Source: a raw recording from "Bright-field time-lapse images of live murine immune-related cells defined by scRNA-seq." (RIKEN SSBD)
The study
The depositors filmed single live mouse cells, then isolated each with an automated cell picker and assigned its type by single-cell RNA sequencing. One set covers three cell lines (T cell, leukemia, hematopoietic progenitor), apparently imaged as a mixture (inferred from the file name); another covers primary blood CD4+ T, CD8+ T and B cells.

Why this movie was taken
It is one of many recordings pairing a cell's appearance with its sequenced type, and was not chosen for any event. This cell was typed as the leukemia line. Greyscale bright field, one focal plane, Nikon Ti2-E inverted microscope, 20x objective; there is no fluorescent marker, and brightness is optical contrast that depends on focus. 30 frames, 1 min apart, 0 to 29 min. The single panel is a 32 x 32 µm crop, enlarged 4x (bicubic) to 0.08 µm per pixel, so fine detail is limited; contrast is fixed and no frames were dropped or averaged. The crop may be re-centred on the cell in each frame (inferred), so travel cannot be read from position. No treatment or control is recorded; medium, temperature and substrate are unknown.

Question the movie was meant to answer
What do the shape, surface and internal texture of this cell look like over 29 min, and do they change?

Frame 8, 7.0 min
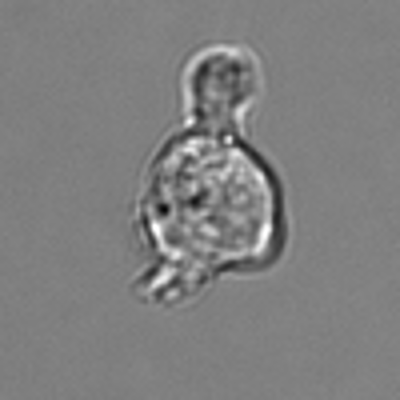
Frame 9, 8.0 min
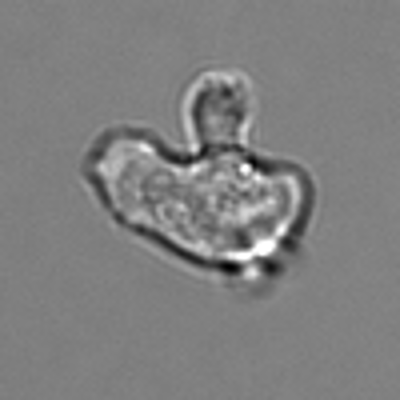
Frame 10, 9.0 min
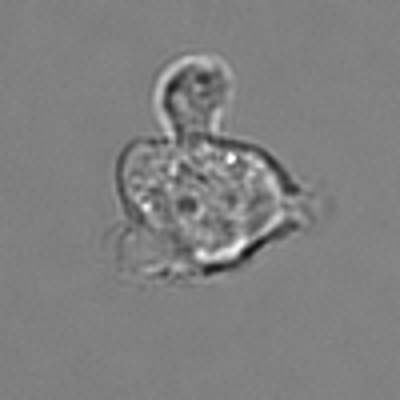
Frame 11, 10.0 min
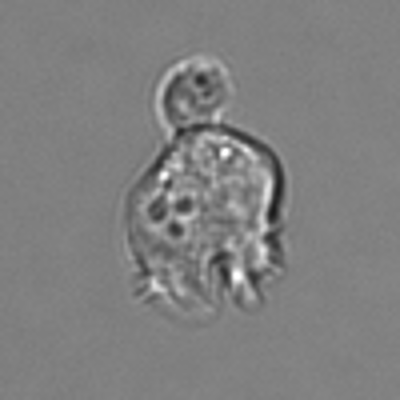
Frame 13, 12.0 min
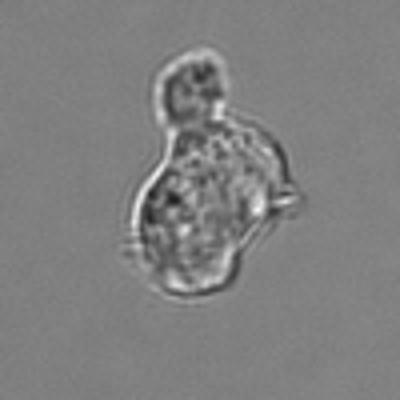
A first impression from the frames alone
Folded flanks become smooth bulges one frame later, which suggests a reusable membrane store. Seen: four times, a flank with folds, prongs or a knob is followed one minute later by an arm or smooth bulge on the same side, and the folds are gone. These are 7 to 8 min (folded process, then broad arm), 12 to 13 min (spike and taut edge, then rounded flank), 15 to 16 min (coarse folds, then clear pocket) and 22 to 23 min (knob and straight edge, then dome). The reverse, a pocket giving way to creases, is seen at 14-15 and 16-17 min. Known: membrane stretches little, so a rapid bulge needs area from folds or from cortex detachment. Inference: folds left by one retraction may prime that flank for the next bulge, a local memory of past shape. The notes suggested unfolding only at 12-13 min. With 1 min sampling, some pairs could be chance, because folds are common.

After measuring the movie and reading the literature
Bulges follow surface folds no more than chance
In one crawling mouse leukemia cell filmed once a minute, only 7 of 24 smooth bulges appeared where a fold had been a minute earlier, which is the number expected by chance, although a weak or seconds-long link could not have been detected.

The decisive test went against the finding. In this one cell, 7 of 24 bulges lay within 20 degrees of a fold present a minute earlier; randomly drawn frames give 7.2. By side, the looser claim, 17 of 24 against 17.8. The test that would show mechanism, a membrane and cortex label at 1-2 s, cannot be run on these data.

What is seen: a knob persists at one pole for 30 frames while the remaining margin carries prongs, ruffles and smooth bulges that change within a minute. Of the reader's four pairs, 12-13 min stands (15 degrees apart). At 7-8 min the arm rose from a smooth flank 60 degrees away and the pronged sector retracted. At 15-16 min the pocket lies beside the folds and a process remains. At 22-23 min an existing protrusion smoothed.

The null has limits. Scoring was mine and unblinded, though 15-degree errors do not change the result. If 12 of 24 bulges had been sited by folds I would usually have detected it (83%); with 8, seldom (27%). So a strong link at one minute is excluded and a weak one is not.

One result cuts the other way. Folds after bulges are somewhat above chance: 10 of 24 against 7.2 (p=0.12), and 7 of 10 against 3.4 in untruncated frames (p=0.01, uncorrected). The second leukemia cell with a lobe does not repeat this (1 of 6), and its fold-to-bulge count is also at chance (3 of 6 against 3.1). A collapsing bulge may leave creases, but that is not folds priming bulges.

Excerpting matters. The depositors' crop cuts the margin in 13 of 30 frames, including three of the four pairs, and focus shifts can hide folds. Neither creates the shape changes, but both can make folds seem to vanish. Sampling at 60 s is slower than the turnover: outline correlation after a minute is 0.10 against 0.06 by shuffle.

I infer ordinary amoeboid front activity opposite a uropod-like rear; neither identity is tested. Folds are commonest opposite the knob, so same-side succession comes cheaply.

The idea that folded membrane supplies bulges is known: nearest opened is PMC13213987, in Ba/F3 cells, which restates the reservoir and finds invaginations also forming during bleb growth; see also PMC9337749 and PMC4807848. Geometry left by earlier shape changes predicts bleb sites in Dictyostelium (PMC5532237). The record reports none of this. Nothing new is left standing.

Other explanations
1. Folds unfold within seconds to feed a bulge (known in other cells). For: the 12-13 min pair. Against as the cause of these pairs: chance-level count, 7-8 min misplaced. Not excluded: 60 s sampling, and reservoir folds are below this resolution. About 12%.
2. A fold marks its flank for the next bulge over a minute (the reader's local memory). Against: 7 of 24 vs 7.2 expected, 7 of 34 folds followed. A weak effect is not excluded. About 5%.
3. Collapsing bulges crumple and leave folds (reverse order only). For: 14-15 and 16-17 min as the reader noted; reverse counts above. Against: p=0.12 in the main test, 1 of 6 in plate3_30. About 30% as a real feature; it may coexist with the best explanation.
4. Bulge sites set by concave geometry next to protrusions, giving bulges beside prongs (7-8, 15-16 min). Curvature was not measured. About 15%, may coexist.
5. Focus change, rolling or crop shifts make folds appear and vanish. Contrast changes strongly between frames (dark rim at 8 min, pale at 11 min). About 20% as a contributor; not the sole cause, since outlines really change.

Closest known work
Nearest opened: PMC13213987, blebbing Ba/F3 cells. Same: it restates that preexisting membrane invaginations can unfold to supply area for bleb growth, and notes earlier links between filopodia-like protrusions and blebs. Differs: fluorescence at high speed, and its own finding is the opposite order (new invaginations form as the bleb grows).
PMC9337749 (opened): review stating that bleb growth was found to depend on unfolding of membrane invaginations (Goudarzi 2017, PMC5939956, not available).
PMC4807848 (opened): excess surface stored in folds and bleb-like protrusions as a reserve for rapid shape change; modelling and electron micrographs. Cites PMC3542801 (Kapustina 2013), not available.
PMC5532237 (opened): Dictyostelium bleb sites predicted from concave geometry, itself left by earlier extensions and retractions; closest to 'memory of past shape'.
PMC9763939 (opened): leukemic B-cell lines with pronounced uropods; human, confined.
Left as new: only a micron-scale visible fold acting as a site memory, for which there is no evidence here.

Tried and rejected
Automated thin-process detection: mask too loose to isolate prongs; replaced by hand-scored polar maps. Its r of -0.21 with radius change, and the fall in radius at folded angles (-0.71 um against +0.18 elsewhere), were set aside as probable regression to the mean, since thin processes coincide with large radius in the same frame (r=0.27); taken at face value they also speak against bulging at folds.
Fold persistence as an alternative local memory: 20 of 34 fold sectors overlap a fold in the next frame, shuffle 20.2, so none.
Cell travel from position: rejected, because the lobe sits at the crop centre in frames 14, 16, 17 and 20-30 but not in the others, so the crop reference appears to switch.
Automatic lobe finding failed in plate3_30 frames 5, 7, 13 and 22; these were left out.
My first draft said folds followed in 10 of 23; the correct denominator is 24. It also called order symmetric; a check shows a weak excess in the reverse direction.
Could not be run: seconds-scale imaging, membrane or cortex label, blinded second scorer, curvature test of bleb sites.

